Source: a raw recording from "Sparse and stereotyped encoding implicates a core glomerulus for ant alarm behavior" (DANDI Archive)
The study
The authors image odour-evoked calcium in the antennal lobe, the brain's first smell centre, of living clonal raider ants (Ooceraea biroi), giving alarm pheromones, general odorants or paraffin oil (negative control), to ask how alarm pheromones are represented across glomeruli and how alike this is between individuals.

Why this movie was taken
It is one of many recordings, here a general odorant given to an ant of the unilateral alarm pheromone series. The worker is 97-104 days into adulthood; its olfactory sensory neurons express GCaMP6s (brighter when calcium rises). Undiluted isopropanol is given from 2.3 to 7.3 s. Right antennal lobe; up is lateral, right anterior, though the picture may be rotated or mirrored. Left panel: fluorescence, dim planes brightened up to 5-fold. Right panel: largest dF/F among the planes against the first two volumes, black 0% or less, white +150%; falls are not shown, and movement or depth drift can cause speckle, patches or bright edges. Maximum projection of 8 of 33 planes, 15 µm apart, 35-140 µm deep, so depths overlap and activity between planes can be missed. Sideways shifts corrected, bleaching not. 40 frames, about 1.2 s apart, 0 to 47.18 s; 0.385 µm per pixel.

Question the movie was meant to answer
Does calcium in the antennal lobe change around isopropanol delivery, and if so where, when and for how long?

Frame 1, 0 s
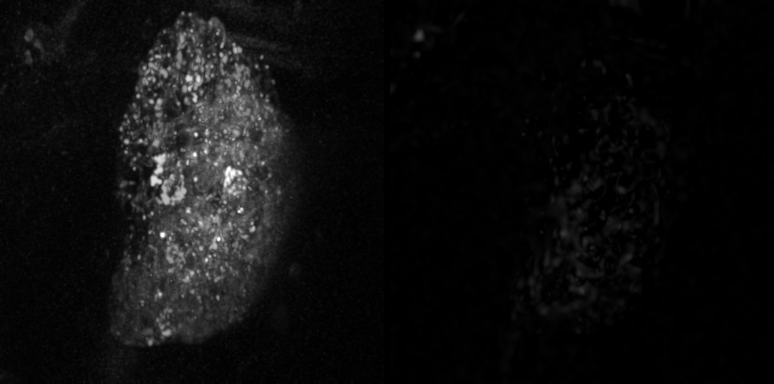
The antennal lobe is at rest, about two seconds before isopropanol arrives. Olfactory sensory neurons in the antenna send their axons here, and those expressing the same odorant receptor generally converge on one glomerulus, a ball of synapses where they contact projection neurons and local interneurons. Clonal raider ants have roughly 500 glomeruli, an expansion linked to their chemical communication. When an odorant opens receptor channels, the sensory neurons fire and calcium enters their terminals, brightening GCaMP6s. Because only sensory neurons carry the indicator, the movie reports the lobe's input rather than its output.

Resting GCaMP6s fluorescence outlines the whole lobe, packed with axons and terminals, while the surrounding brain stays dark. Individual glomeruli are hard to separate because depths overlap. The brightest clumps and granules need not be active; they could be dense axon bundles, accumulated indicator or autofluorescent material. The dF/F map holds only faint flecks and arcs, probably noise and slight movement, and it should be near zero since this volume helps define the baseline.

The test is whether isopropanol, a general odorant rather than an alarm pheromone, raises calcium in particular glomeruli, many of them, or none, and for how long.

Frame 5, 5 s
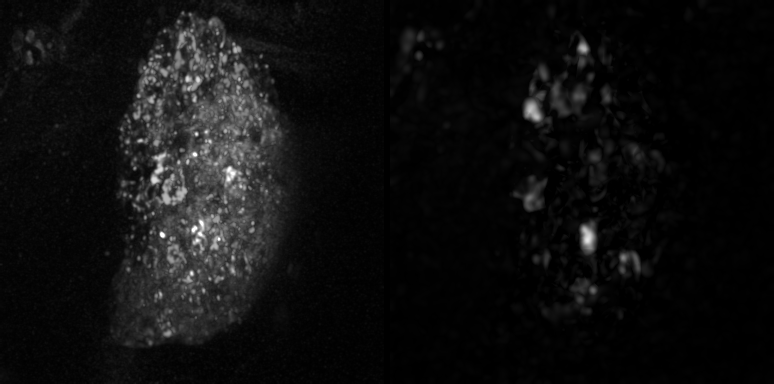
Isopropanol is probably now driving calcium into the sensory terminals of a small set of glomeruli, while most of the lobe shows little rise. Up to about 2 s the dF/F map only flickers. Faint, scattered rises appear at about 4 s, the strongest of them in the medial half of the lobe, where a compact patch reaches about +120% by 5 s. A patch on the posterior-lateral edge and a smaller one near the lateral tip are almost as strong, at about +100%, with weaker ones along the posterior margin, anterior-medially and more medially. The same sites brighten in the resting fluorescence, as a calcium rise requires.

Compact, separated patches fit odorant receptors tuned to isopropanol: only the neurons carrying them fire, and their axons converge on particular glomeruli. The lag of one to three seconds after valve opening probably combines odour travel, slow volume sampling and the gradual rise of GCaMP6s.

Resting structures away from these patches match the baseline about as well as the baseline volumes match one another, so movement is unlikely to explain the strong patches, although weak or ragged ones remain less certain. Persistence and decay after 7.3 s will show how long the input lasts.

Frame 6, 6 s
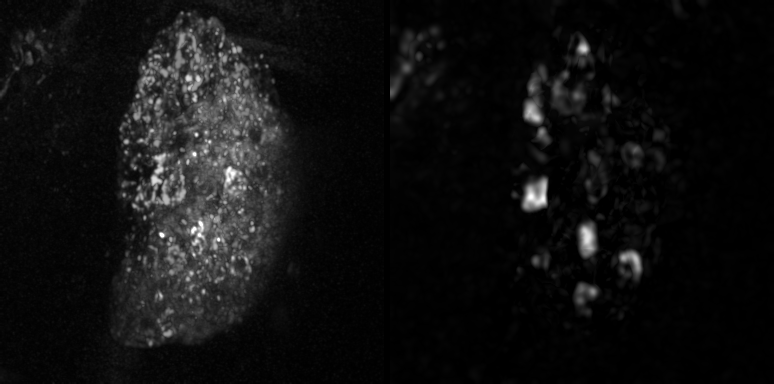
With isopropanol still flowing, calcium keeps building in the sensory terminals of a few glomeruli, but on different schedules. The posterior-margin patch, only about +50% at 5 s, is now among the strongest at about +135%, whereas the medial and posterior-lateral patches hold near their earlier levels. An anterior-medial patch strengthens into an arc, and a more medial one becomes more solid. Most of the lobe still shows little rise.

Staggered rises probably reflect receptors that differ in sensitivity to isopropanol as its concentration builds at the antenna, although GCaMP6s kinetics and coarse sampling could contribute. The arc may be a glomerular rim: in honeybees, sensory axon branches lie mainly in the outer region of each glomerulus (PMC4148592). A partial optical section could look similar.

Growth at the same sites over successive volumes favours odour-evoked input over flicker. The resting structures beside the posterior patch change mainly by brightening where that patch lies, and anatomy elsewhere stays as well aligned with baseline as before. A thin process posterior-lateral to the lobe also lights up, while the bright bodies beside it barely change. It may be an indicator-bearing neurite that responds too, but its identity is unknown and a local shift is not excluded.

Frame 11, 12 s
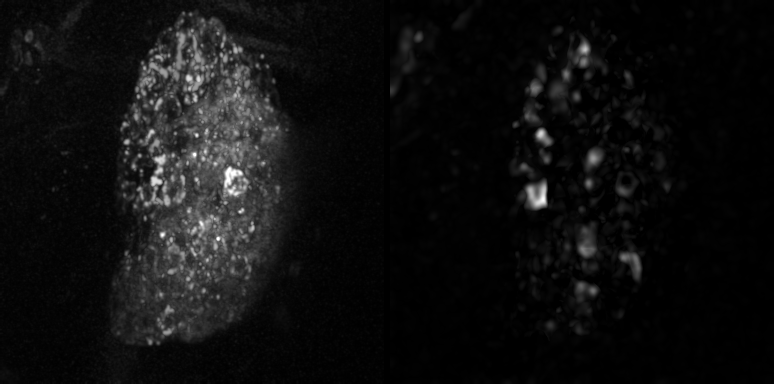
The sensory input outlasts isopropanol delivery and then declines unevenly. After the valve closes at 7.3 s, several responding sites peak near 8 s and most hold until about 10 s, though the posterior-lateral patch has by then lost about a third. By 12 s that patch, the medial patch and the anterior-medial arc have clearly dimmed, while the posterior-margin patch stays strong and a small one just lateral to it persists. A central site, weak before, becomes compact at 8 s and broadens by 12 s.

Lingering odour at the antenna, continued receptor firing and slow GCaMP6s decay could all extend the signal. Different decay rates may reflect receptor sensitivity, with the most sensitive neurons firing longest as isopropanol clears.

Movement is unlikely to have made the rise, because the resting anatomy stays close to baseline through 10 s. By 11-12 s, however, speckle increases and a resting clump in the anterior half turns into a ring with a matching dF/F rim, so displacement may exaggerate the late dimming and the broadened central signal is uncertain. The process outside the lobe fades gradually after 10 s, as a calcium transient would.

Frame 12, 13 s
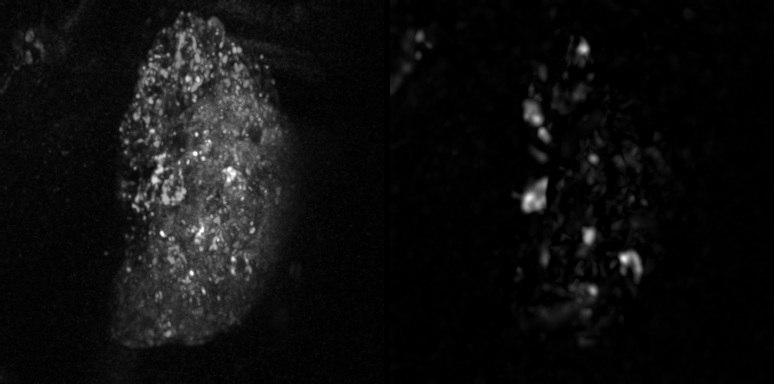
The sites that seemed to be losing calcium at 12 s are bright again at 13 s, almost six seconds after the valve closed, so brain movement probably explains much of that dip. The posterior-lateral patch, the medial patch and the anterior-medial arc all strengthen together, while the anterior resting clump loses its ring shape and the matching dF/F rim disappears. Sensory terminals without a new odour pulse would not be expected to recover together in about a second, but tissue moving back through the sampled planes could do this. The process outside the lobe does not recover with them.

This weakens my earlier reading that the uneven decline reflected receptor sensitivity. A smaller, real decline remains: compared with the similarly placed volume at 8 s, the posterior-lateral patch is lower by almost a third, the medial patch and lateral tip by about a fifth, and the posterior-margin patch by about a tenth. The broad central signal has shrunk to a small spot, so its enlargement was probably mostly movement.

The posterior-margin patch stays strong through both positions, which is compatible with lasting calcium in its terminals, although its changing outline shows that movement affects it as well.

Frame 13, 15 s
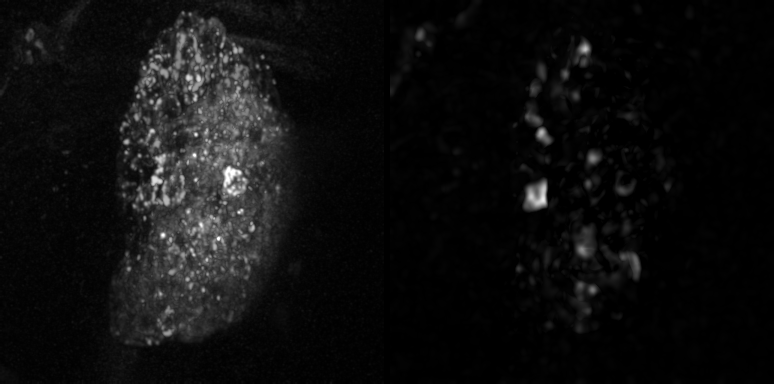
The brain has probably shifted back to the position it held at 12 s, so the new dimming need not mean that the sensory terminals lost calcium. The posterior-lateral patch and anterior-medial arc fade within one volume and the medial patch becomes broader and weaker, while the anterior resting clump opens into a ring with a matching dF/F rim and the central spot enlarges again. This repeat of the 12 s pattern supports movement between two positions, perhaps as the ant's muscles or gut move the brain, and means decay is best judged between volumes with similar anatomy. The process outside the lobe has almost gone, in a steady fade that does not follow this back-and-forth.

The posterior-margin patch remains the strongest signal more than seven seconds after valve closure. Its survival in both positions favours sustained calcium in those terminals, from lingering isopropanol or prolonged receptor firing, although its changing outline leaves its true size and time course uncertain. The small patch just lateral to it also persists.

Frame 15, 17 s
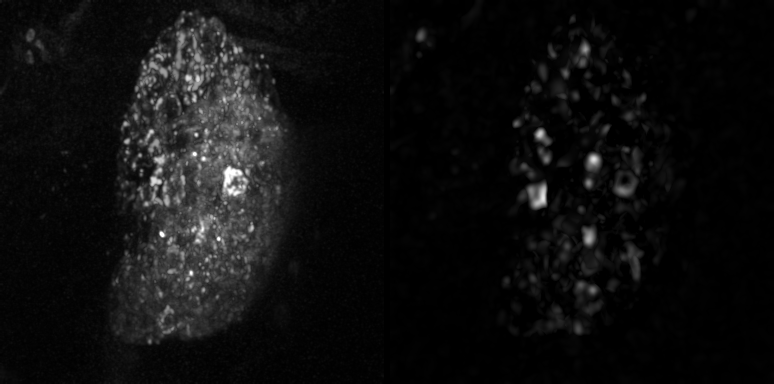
The brain has probably moved further along the shift seen at 15 s, so most of the new pattern reflects different tissue entering the sampled planes rather than fresh sensory input. Speckle now spreads across the whole lobe, the anterior resting clump's dF/F rim closes into a nearly complete ring, and the central spot brightens sharply at 16 s and stays compact at 17 s. No odour has been given for over eight seconds, and the central spot again strengthens as the anatomy shifts, as it did at 12 s.

The medial patch nearly vanishes at 16 s, then a smaller, brighter spot appears slightly lateral to it, where a resting clump has also brightened. That spot may be a neighbouring structure, not recovered calcium in the same terminals. The anterior-medial arc keeps fading, but movement hides how much of this is true decay.

The posterior-margin patch narrows only slightly and stays strong, and its small lateral neighbour persists. They remain the best candidates for lasting calcium, though a lasting depth offset could also help maintain them.

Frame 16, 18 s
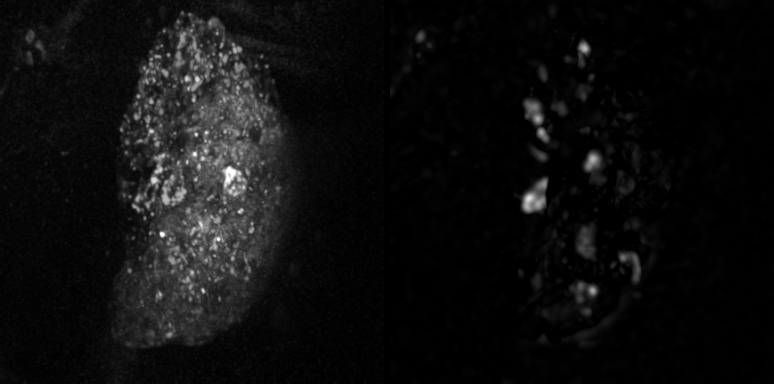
The brain has probably moved back toward the position seen at 13 s, bringing the odour-responsive terminals into view again almost 11 s after valve closure. Speckle drops across the lobe, the anterior clump's dF/F rim fades, and the posterior-lateral patch, anterior-medial arc and more medial patch recover within one volume. Such joint recovery without a new odour pulse again favours movement, although the sites' repeated return suggests that calcium there is still above baseline.

The compact medial spot gives way to a broader, dimmer patch. That fits different tissue having been sampled at 17 s, and the dimness may reflect some true calcium decay. The posterior-margin patch broadens and stays strongest, with its small lateral neighbour still present.

The central spot also survives this shift, unlike at 13 s, so movement alone explains it less well than I suggested; late calcium there is possible. However, a faint rim along the medial edge suggests that alignment is still imperfect.

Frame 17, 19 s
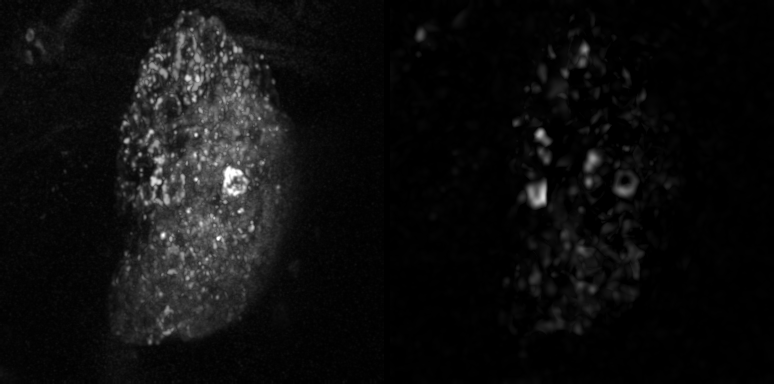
The brain has probably shifted again toward the position seen at 15-17 s, so this one-volume drop cannot be read as the sensory terminals losing calcium together. Speckle returns across the lobe, and the anterior resting clump opens with a complete dF/F ring, while the large posterior-lateral patch almost disappears, the anterior-medial arc is nearly lost and the medial patch breaks into faint fragments. The ring marks that clump changing in section, rather than convincing activity in a glomerular rim.

Almost 12 s after valve closure, the posterior-margin patch remains strong but shrinks to a U, and two small spots just lateral to it persist. This continues to favour lingering calcium in those terminals, although the changed outline shows that they are not sampled as before.

The central spot now dims and splits, although it was bright and compact during the similar displacement at 17 s. Declining calcium or a slightly different depth could explain this, so its late response remains unresolved.

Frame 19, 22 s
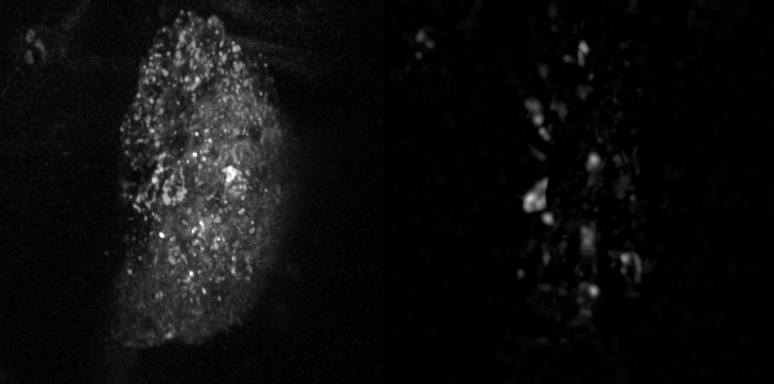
The brain has probably swung back toward its 18 s position, and several responding glomeruli are still above baseline more than 14 s after valve closure. At 21 s the lobe remains displaced, with speckle and the anterior ring still present. By 22 s both have largely faded, while the posterior-lateral patch returns as a chain of spots, the anterior-medial arc reforms and the more medial patch brightens. Recovery within one volume, without new odour, again points to resampling of terminals that still hold some calcium.

The posterior-margin patch fills out from a U to a solid wedge and remains the strongest candidate for lasting input. A small spot just medial to it becomes clear. The medial patch is compact at 21 s, then broad and dim, repeating the 17-18 s change.

The central spot is compact in both positions, so its dimming and splitting at 19 s were probably not lasting decay. A slow or late calcium rise there is now more plausible, although a lasting depth offset could also maintain it.

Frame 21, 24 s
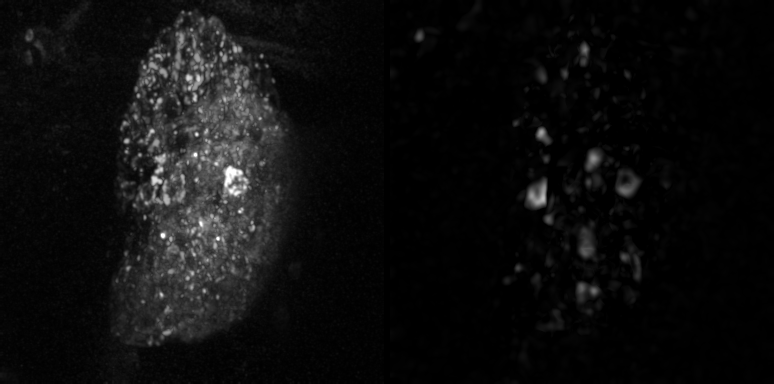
Several sensory inputs still hold raised calcium about 16 s after valve closure, but the brain shifts again between 23 and 24 s. With the anatomy almost unchanged from 22 to 23 s, the posterior-margin patch, central spot, medial patch and anterior-medial arc barely change, so any real decay is slow over this interval.

By 24 s the anterior resting clump has opened into a complete dF/F ring, and the posterior-lateral chain is reduced to the one compact spot that persists in both positions. These joint changes again favour displaced tissue over sudden loss of input. The arc dims, and the posterior-margin patch becomes hollow and U-shaped but remains strong.

The medial patch stays broad, rather than compact as at 17 and 21 s, so my two-position description was too simple: the brain probably passes through several depths or tilts. The central spot persists and broadens slightly, which supports late calcium there, although a lasting depth offset still cannot be excluded.

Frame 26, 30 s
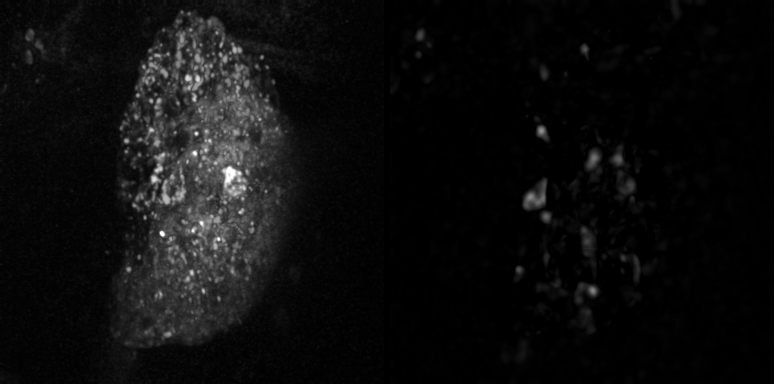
The sensory input from isopropanol is fading at most sites almost 23 s after valve closure, while the brain keeps shifting. The anterior resting clump shows its dF/F ring at 24-25 s, loses most of it at 27 s, regains it at 28 s and loses it again at 29 s. The posterior-margin patch alternates in step between a hollow U and a fuller wedge, so its outline reflects which part of the terminals is sampled.

The volumes at 27, 29 and 30 s match the resting anatomy about as well as the baseline volumes match one another, so they give a cleaner measure. Since 23 s, the posterior-lateral patch has fallen from about +57% to +11%, the lateral tip from +80% to +40% and the anterior-medial arc from +50% to +25%. The posterior-margin patch has dropped from +90% to about +60% and the more medial site less, so both still hold calcium. Resting fluorescence elsewhere has lost only about 5% since the start, too little for bleaching to explain this. The terminals are probably clearing calcium at different rates. The central spot persists near +50%, again favouring late calcium there.

The medial patch is compact at 25, 27 and 29 s, nearly absent at 28 s and broad at 30 s, so its shape does not track the clump's position as I first suggested. A new spot just lateral to the clump at 30 s is probably displaced tissue.

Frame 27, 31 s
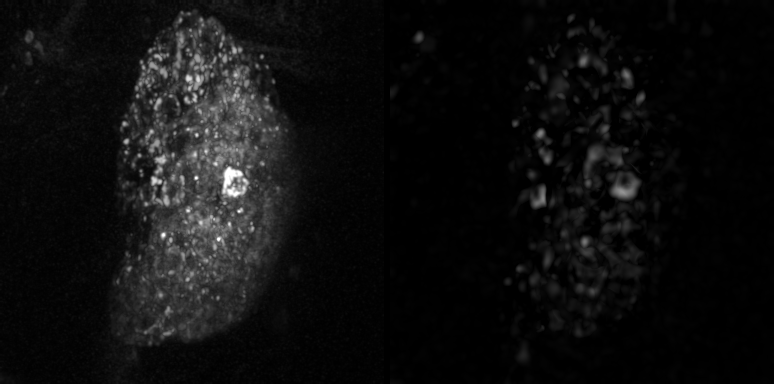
The brain has probably made another large shift, like those at 17 and 19 s, so the rises scattered across the lobe at 31 s are unlikely to be new sensory input. No odour has been given for almost 24 s, yet speckle appears everywhere within one volume. The anterior resting clump brightens and opens, and its dF/F ring, faint at 30 s, is now complete and among the strongest signals on the map.

The odour-responsive sites change together, as displacement would predict. The posterior-margin patch shrinks from a wedge to a small U, the spot just medial to it disappears, the anterior-medial arc is lost, and the broad medial patch gives way to a compact spot. These losses therefore say little about calcium clearance.

The central spot spreads into a dimmer arch reaching the spot just lateral to the clump. Its outline clearly depends on which tissue is sampled, so the case I made for late calcium there is weaker.

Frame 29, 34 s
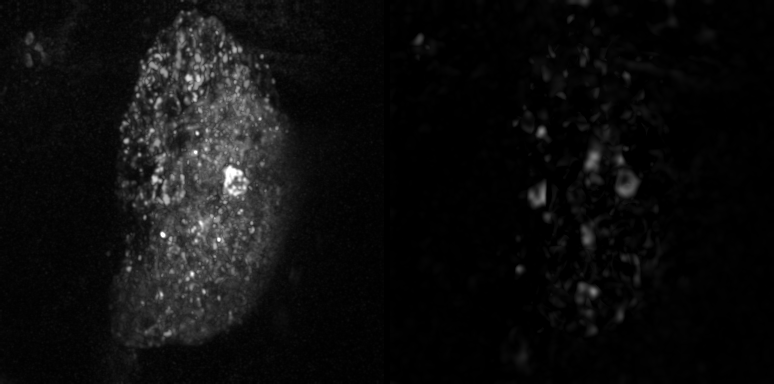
The brain has probably moved only part of the way back by 34 s, and a few sensory inputs still appear above baseline almost 27 s after valve closure. At 33 s the lobe is still displaced, with widespread speckle, a complete anterior dF/F ring and a small posterior-margin U. One volume later the speckle drops sharply and the ring dims but stays closed, so this is probably an intermediate depth or tilt.

The posterior-margin U enlarges, the small spot medial to it returns, the medial patch lengthens and brightens, and the more medial patch stands out again. The anterior-medial arc is only faintly restored. Recovery without new odour fits terminals with residual calcium being resampled, not fresh firing.

The central arch condenses by 33 s, before the speckle clears, and remains compact at 34 s. Its spread at 31 s was therefore brief, and late calcium there remains possible, though a lasting depth offset could also explain it.

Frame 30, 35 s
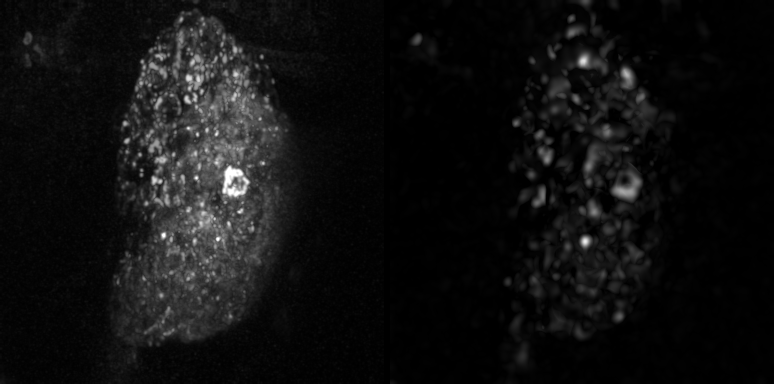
The brain has probably made another large shift, back toward the position seen at 31 s, so the many rises at 35 s are unlikely to be fresh sensory input almost 28 s after valve closure. Speckle fills the lobe within one volume, the anterior resting clump opens wider with a brighter dF/F ring, and strong spots appear near the lateral tip and along the anterior-lateral edge. Such scattered gains, arriving together without odour, fit new tissue entering the sampled planes.

The odour-responsive sites change as in earlier displacements. The posterior-margin patch shrinks to a small hooked remnant, the spot medial to it disappears, the more medial patch is lost in speckle, and the elongated medial patch gives way to a compact, bright spot with a dimmer one lateral to it. None of this measures calcium clearance.

The central spot again spreads into a dim arch, as at 31 s. I called that spread brief, but its return with displacement points to position-dependent sampling, weakening the case for late calcium there.

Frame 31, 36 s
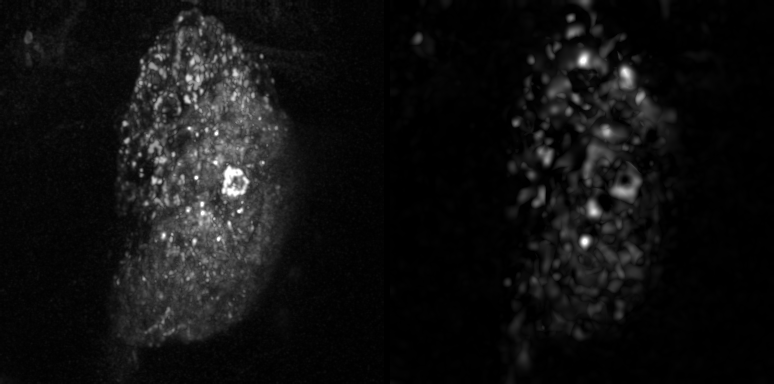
The brain has probably shifted further beyond its 35 s position, to the point least like the resting anatomy so far, so the sensory terminals show no convincing new response about 29 s after valve closure. The complete dF/F ring of the anterior resting clump persists, and the spots near the lateral tip and along the anterior-lateral edge strengthen while the speckle across the lobe grows. Such gains, spread over the whole lobe and continuing the direction of the 35 s shift, fit tissue at a displaced depth or tilt better than a burst of firing.

The clearest local gain is in the dim spot just lateral to the compact medial spot, which becomes nearly as bright. Resting granules nearby sharpen at the same time, so a small depth change is more likely than calcium entering one glomerulus, although late local activity cannot be excluded.

The posterior-margin hook barely changes, so any real decay is slow over this single volume. The central arch also persists, consistent with the position-dependent sampling suggested at 35 s.

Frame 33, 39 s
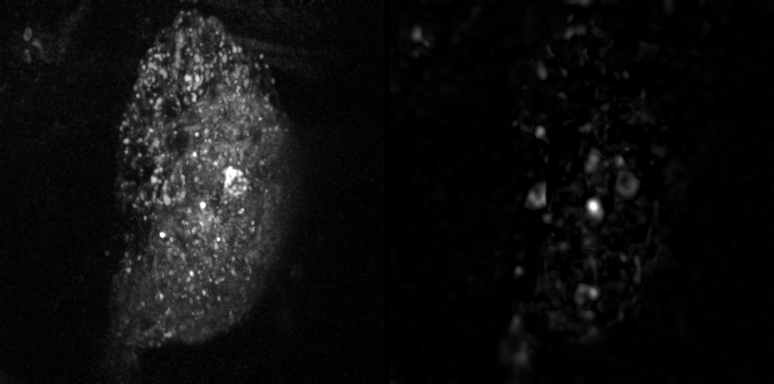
The brain has probably swung back toward its resting alignment between 38 and 39 s, showing that a few sensory inputs may still hold calcium more than 31 s after valve closure. Speckle clears in one volume, the strong lateral-tip and anterior-lateral spots vanish, and the anterior clump's dF/F ring fades to a dim disc. The posterior-margin hook opens into a larger U, while the small spot medial to it and the more medial patch return. Without new odour, this fits residual calcium being resampled, although incomplete realignment could also raise dF/F.

The central arch had already condensed at 38 s and stays compact but dim, so late calcium there remains unresolved.

The compact medial spot dims at 38 s and disappears by 39 s, whereas its lateral neighbour brightens throughout and becomes the strongest signal. Its growth through the realignment makes my depth-change explanation at 36 s less secure: late local activity is possible, but the signal coincides with a sharp resting granule, so a granule newly in section remains likely.

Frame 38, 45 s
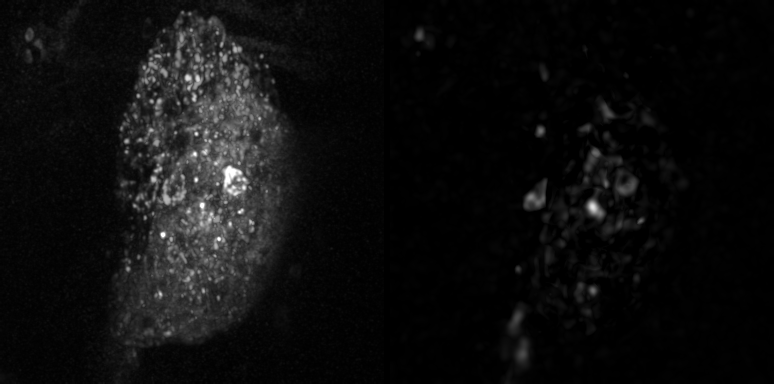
Two of the early sites have now returned almost to baseline about 34-38 s after valve closure, whereas a few others may still hold calcium, and nothing here resembles a new odour response. The brain keeps moving: the anterior resting clump's dF/F ring almost disappears at 41 s, returns strongly at 42 s with scattered lateral spots, then weakens by 45 s. At 41 and 45 s, when the anatomy is about as close to rest as at 22-23 s, the posterior-lateral patch is only about +5% and the lateral tip about +10%, so input there has probably ended.

The posterior-margin patch follows the shifts, filling to a wedge at 41 s, shrinking to a small U at 42-44 s and filling again at 45 s. It is near +60% at both 41 and 45 s, as it was at 30 s, which suggests a plateau from very slow calcium clearance or a lasting depth offset. Tissue just beyond the lobe's posterior-medial end has stayed brighter since 35 s in every position, so some slow drift is present.

The strong spot lateral to the former medial spot dims at 42 s, partly recovers at 44 s, then dims and elongates at 45 s. Its resting granule also weakens, favouring changed sampling, although fading local calcium remains possible.

The central spot broadens into an arch at 40-41 s even as the clump's ring fades, so I tied that arch too closely to the displaced position.

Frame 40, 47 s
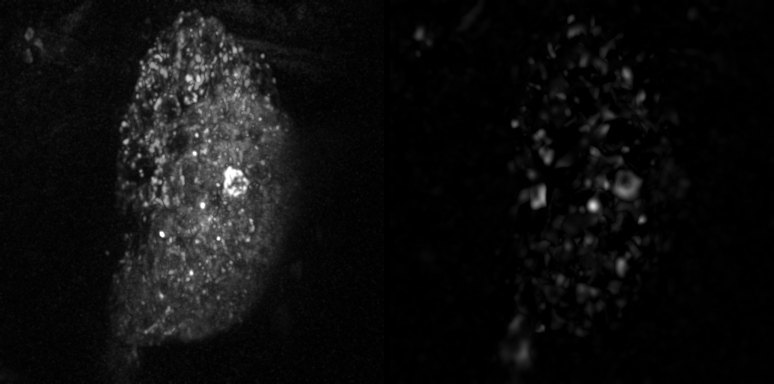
The brain has probably shifted again as the recording ends, so the rises scattered across the lobe about 40 s after valve closure are unlikely to be fresh sensory input. Speckle spreads at 46 s and persists at 47 s as the anterior clump's dF/F ring strengthens, the posterior-margin wedge shrinks to a U and the central arch breaks into faint fragments. A posterior resting ring also dissolves.

A spot medial to the clump appears only at 46 s, together with a resting granule. The strong spot lateral to the former medial site becomes round by 47 s and coincides with a sharp granule, again favouring changed sampling over late calcium.

The early build-up at a few separated sites from about 4 s, largely held until 10 s, is well supported as an isopropanol response. In volumes with similar anatomy the posterior-lateral patch, the lateral tip and the arc decayed over tens of seconds, the first two almost to baseline by 41-45 s. Only the duration at sites such as the posterior margin, which never clearly returns to baseline, remains unresolved, because late calcium there cannot be separated from slow drift.

